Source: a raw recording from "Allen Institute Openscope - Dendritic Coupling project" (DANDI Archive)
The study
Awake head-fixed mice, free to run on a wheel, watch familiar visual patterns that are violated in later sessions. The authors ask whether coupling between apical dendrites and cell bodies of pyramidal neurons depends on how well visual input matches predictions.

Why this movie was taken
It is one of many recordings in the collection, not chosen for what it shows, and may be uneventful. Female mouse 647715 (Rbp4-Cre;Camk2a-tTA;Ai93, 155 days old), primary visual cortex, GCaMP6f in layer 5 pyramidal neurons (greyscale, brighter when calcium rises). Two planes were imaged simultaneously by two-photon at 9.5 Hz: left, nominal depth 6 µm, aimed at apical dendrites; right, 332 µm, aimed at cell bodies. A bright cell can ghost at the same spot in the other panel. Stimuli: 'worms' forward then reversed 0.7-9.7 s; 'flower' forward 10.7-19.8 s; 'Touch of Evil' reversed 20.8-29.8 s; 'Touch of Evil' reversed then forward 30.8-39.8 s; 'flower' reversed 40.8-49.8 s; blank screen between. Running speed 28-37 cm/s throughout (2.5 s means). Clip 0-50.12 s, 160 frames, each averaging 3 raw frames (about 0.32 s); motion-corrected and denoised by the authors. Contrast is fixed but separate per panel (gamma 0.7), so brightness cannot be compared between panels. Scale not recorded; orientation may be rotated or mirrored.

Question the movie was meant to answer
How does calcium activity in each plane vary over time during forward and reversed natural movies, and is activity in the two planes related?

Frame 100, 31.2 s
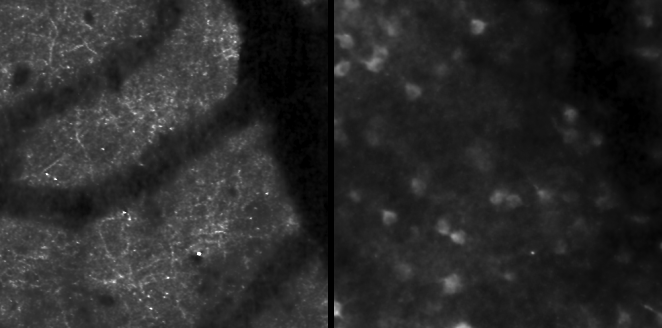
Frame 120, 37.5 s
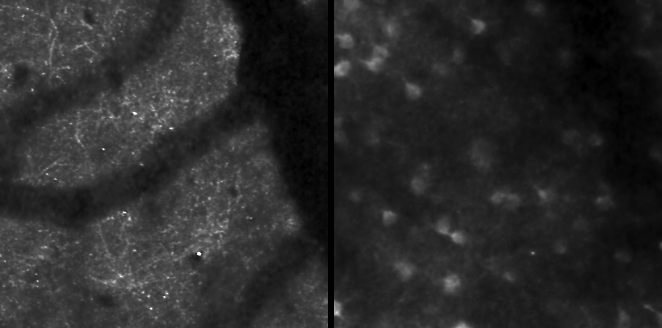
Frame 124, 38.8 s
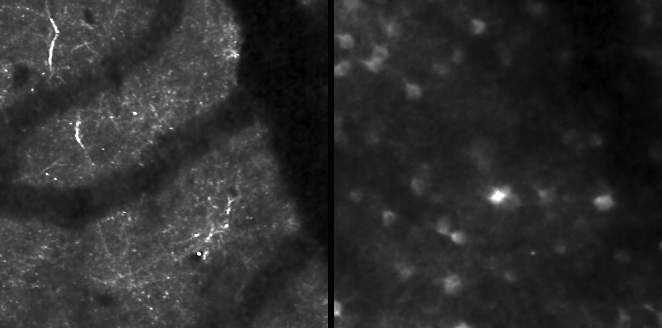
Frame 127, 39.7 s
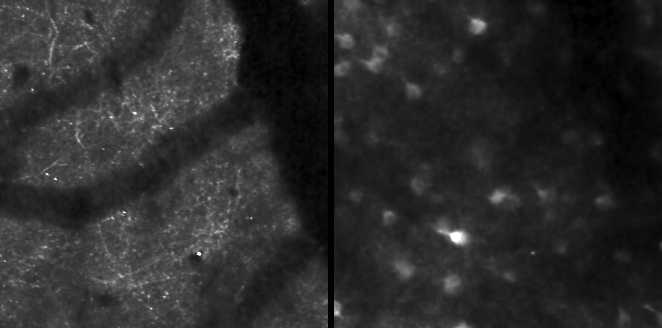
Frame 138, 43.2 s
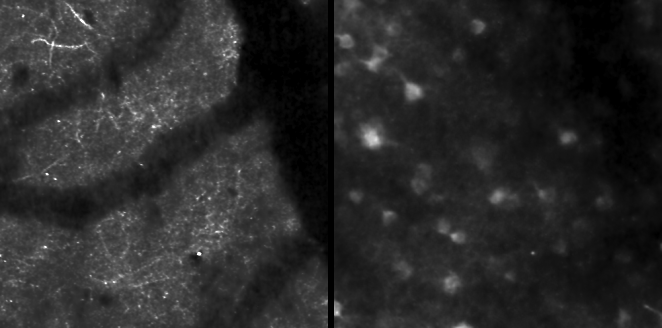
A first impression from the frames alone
One soma and two tuft branches fire together in five strong bouts. Seen: the lobe and both branches rise at 26.2, 27.4, 28.4, 38.5 and 43.8 s, with different bystander somata at different bouts. The adjoining lobe does not follow. The bright branches do not overlie the soma, so ghosting does not explain it. Inference: they are very probably one layer 5 neuron sampled at both ends, and its coupling holds across three stimulus conditions. This is the clip's strongest direct evidence that the planes are related.

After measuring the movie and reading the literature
One cell body and two surface branches co-fire
In a mouse's visual cortex, one deep cell body and two thin branches near the brain surface brightened together five times, and one of those branches matched the same cell body four days earlier, so they are probably one neuron; but some weaker bursts of the cell body left the branches nearly dark.

The decisive test, tracing an apical trunk from soma to tuft, cannot be run on this movie, so what follows is identity by activity. Layer 5 pyramidal cells send an apical dendrite to the surface, and parts of one cell should brighten together.

Seen: in 5 of 5 named bouts, forming 3 separated episodes, two branches on either side of a surface vessel and one lobe of a somatic doublet rise together, the soma peaking with them or one frame later. Correlations are 0.82-0.89, while the adjoining lobe is near zero. Of 42 somatic regions this one ranks first (0.84, next 0.19), and still does when any one episode is removed. The soma's true ghost, about 3% in slope, lies at its own position, away from the branches. Bystander cells differ between bouts.

High correlation is not specific by itself: 22 of 42 somata find some matching patch in the superficial panel. The weightier evidence is recurrence. Four days earlier, in the same mouse at rest, a search of the whole panel with this lobe's trace finds its largest match at branch B's predicted place. Branch A does not clearly recur, and there B's correlation of 0.71 only just exceeds the best shifted value for any soma, 0.67. A third session is untestable because the lobe is silent. I therefore give 0.9 that the lobe and B are one neuron and 0.85 for all three.

The reader's further inference, that coupling holds across conditions, is too strong. Of 11 somatic events in two sessions, 7 recruit B well and 4 give 2-13 units against noise reaching 7-9. Those four are among the weaker events; the pooled rank correlation is 0.81, but the earlier session alone is not significant. At 47.9 s fixed puncta near B have lost about a third of their contrast, so a focus shift may help explain that case. It is a less likely cause in the earlier session, where failures fall either side of a strong response.

Denoising, three-frame averaging and two-plane crosstalk could blur timing, and display clipping could distort amplitudes; none would make these distant structures alone co-fire. A 50 s excerpt does limit the number of events. The cause of the failures is untested.

Nearest known work, Francioni and colleagues (PMC6974354), already reports correlated tuft branches, high soma coupling and loss of about 40% of somatic events, chiefly small ones, before the tuft, attributed to low-frequency back-propagating spikes. No paper on this dandiset was found. What remains is one useful example pair, not a new phenomenon.

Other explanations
(a) Two co-tuned neurons: about 0.09. For: no trunk trace, dense labelling, only 3 separated episodes, cells outside the field unseen, many somata find some left match. Against: S1 first of 42 under every leave-one-out, next soma at most 0.28, and B's place is re-found in another session.
(b) Crosstalk between planes: about 0.01. The branches do not overlie S1; the true ghost sits at S1's xy with about 3% slope.
(c) Motion, averaging or denoising artefact creating the co-firing: about 0.01. S2 and control areas do not rise and bystanders differ.
(d) Weak branch responses come from axial focus drift, clipping or low GCaMP6f sensitivity: about 0.25 overall, and a likely contributor at 47.9 s. For: puncta contrast 0.68 there; B/A ratio falls 1.47 to 0.73 to 0.38. Against: a 32% contrast loss is smaller than the roughly tenfold fall in B, puncta contrast is 0.86 at 41.9 s, and the earlier session's failures at 11.7 and 40.3 s fall either side of a strong response at 34.7 s.

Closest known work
Nearest: PMC6974354 (Francioni 2019, opened in part). Same: awake mouse V1 layer 5, GCaMP6, soma, trunk and tuft; tuft branches correlated at 0.92, soma-trunk 0.74; about 40% of somatic events lost before the tuft, mostly small ones, some fairly large; coupling unaffected by locomotion or visual stimulation (captions of Figs 1-3 and Videos 1-2 describe such events). Different: sparse labelling with reconstruction, semi-simultaneous planes 170 µm apart, gratings or darkness. Left as new here: only one untraced example pair, about 326 µm nominal separation, natural movies, one branch re-found after four days. It cites Beaulieu-Laroche 2019 for similar coupling (not found by my search, not opened).
PMC10860604 (opened by passage). Same: same programme, pattern violations, layer 5 somata and dendrites. Different: not the same neurons.
PMC10192216 (opened by passage). Same: fields tracked over days; several dendritic ROIs may belong to one neuron. Different: no soma-tuft pair in passages read.
PMC8979587 (abstract only). Same: back-propagating calcium fails in some branches. Different: layer 2/3 cells.

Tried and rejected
Trunk path from B to the soma's xy: point tests at (140,180), (155,170) and (157,185) were flat (r -0.26 to 0.24) and the end blob is soma ghost; one spot at (120,167) follows the branches. Dendrite-only event at 26 s in rec_15984520: neighbouring branches in the ROI; B at (74,158) stays flat. A second strip below A's predicted place there, (47,112), rises with one of the two B events only and correlates 0.41 with S1, so not counted as A recurring. Rising soma-branch gain through the clip: confounded by clipping, calcium build-up and puncta contrast loss. Branch leading soma: explained by slower somatic decay. Pair test in rec_15984640: not testable. Movies from other mice not opened, since the claim is about one cell.

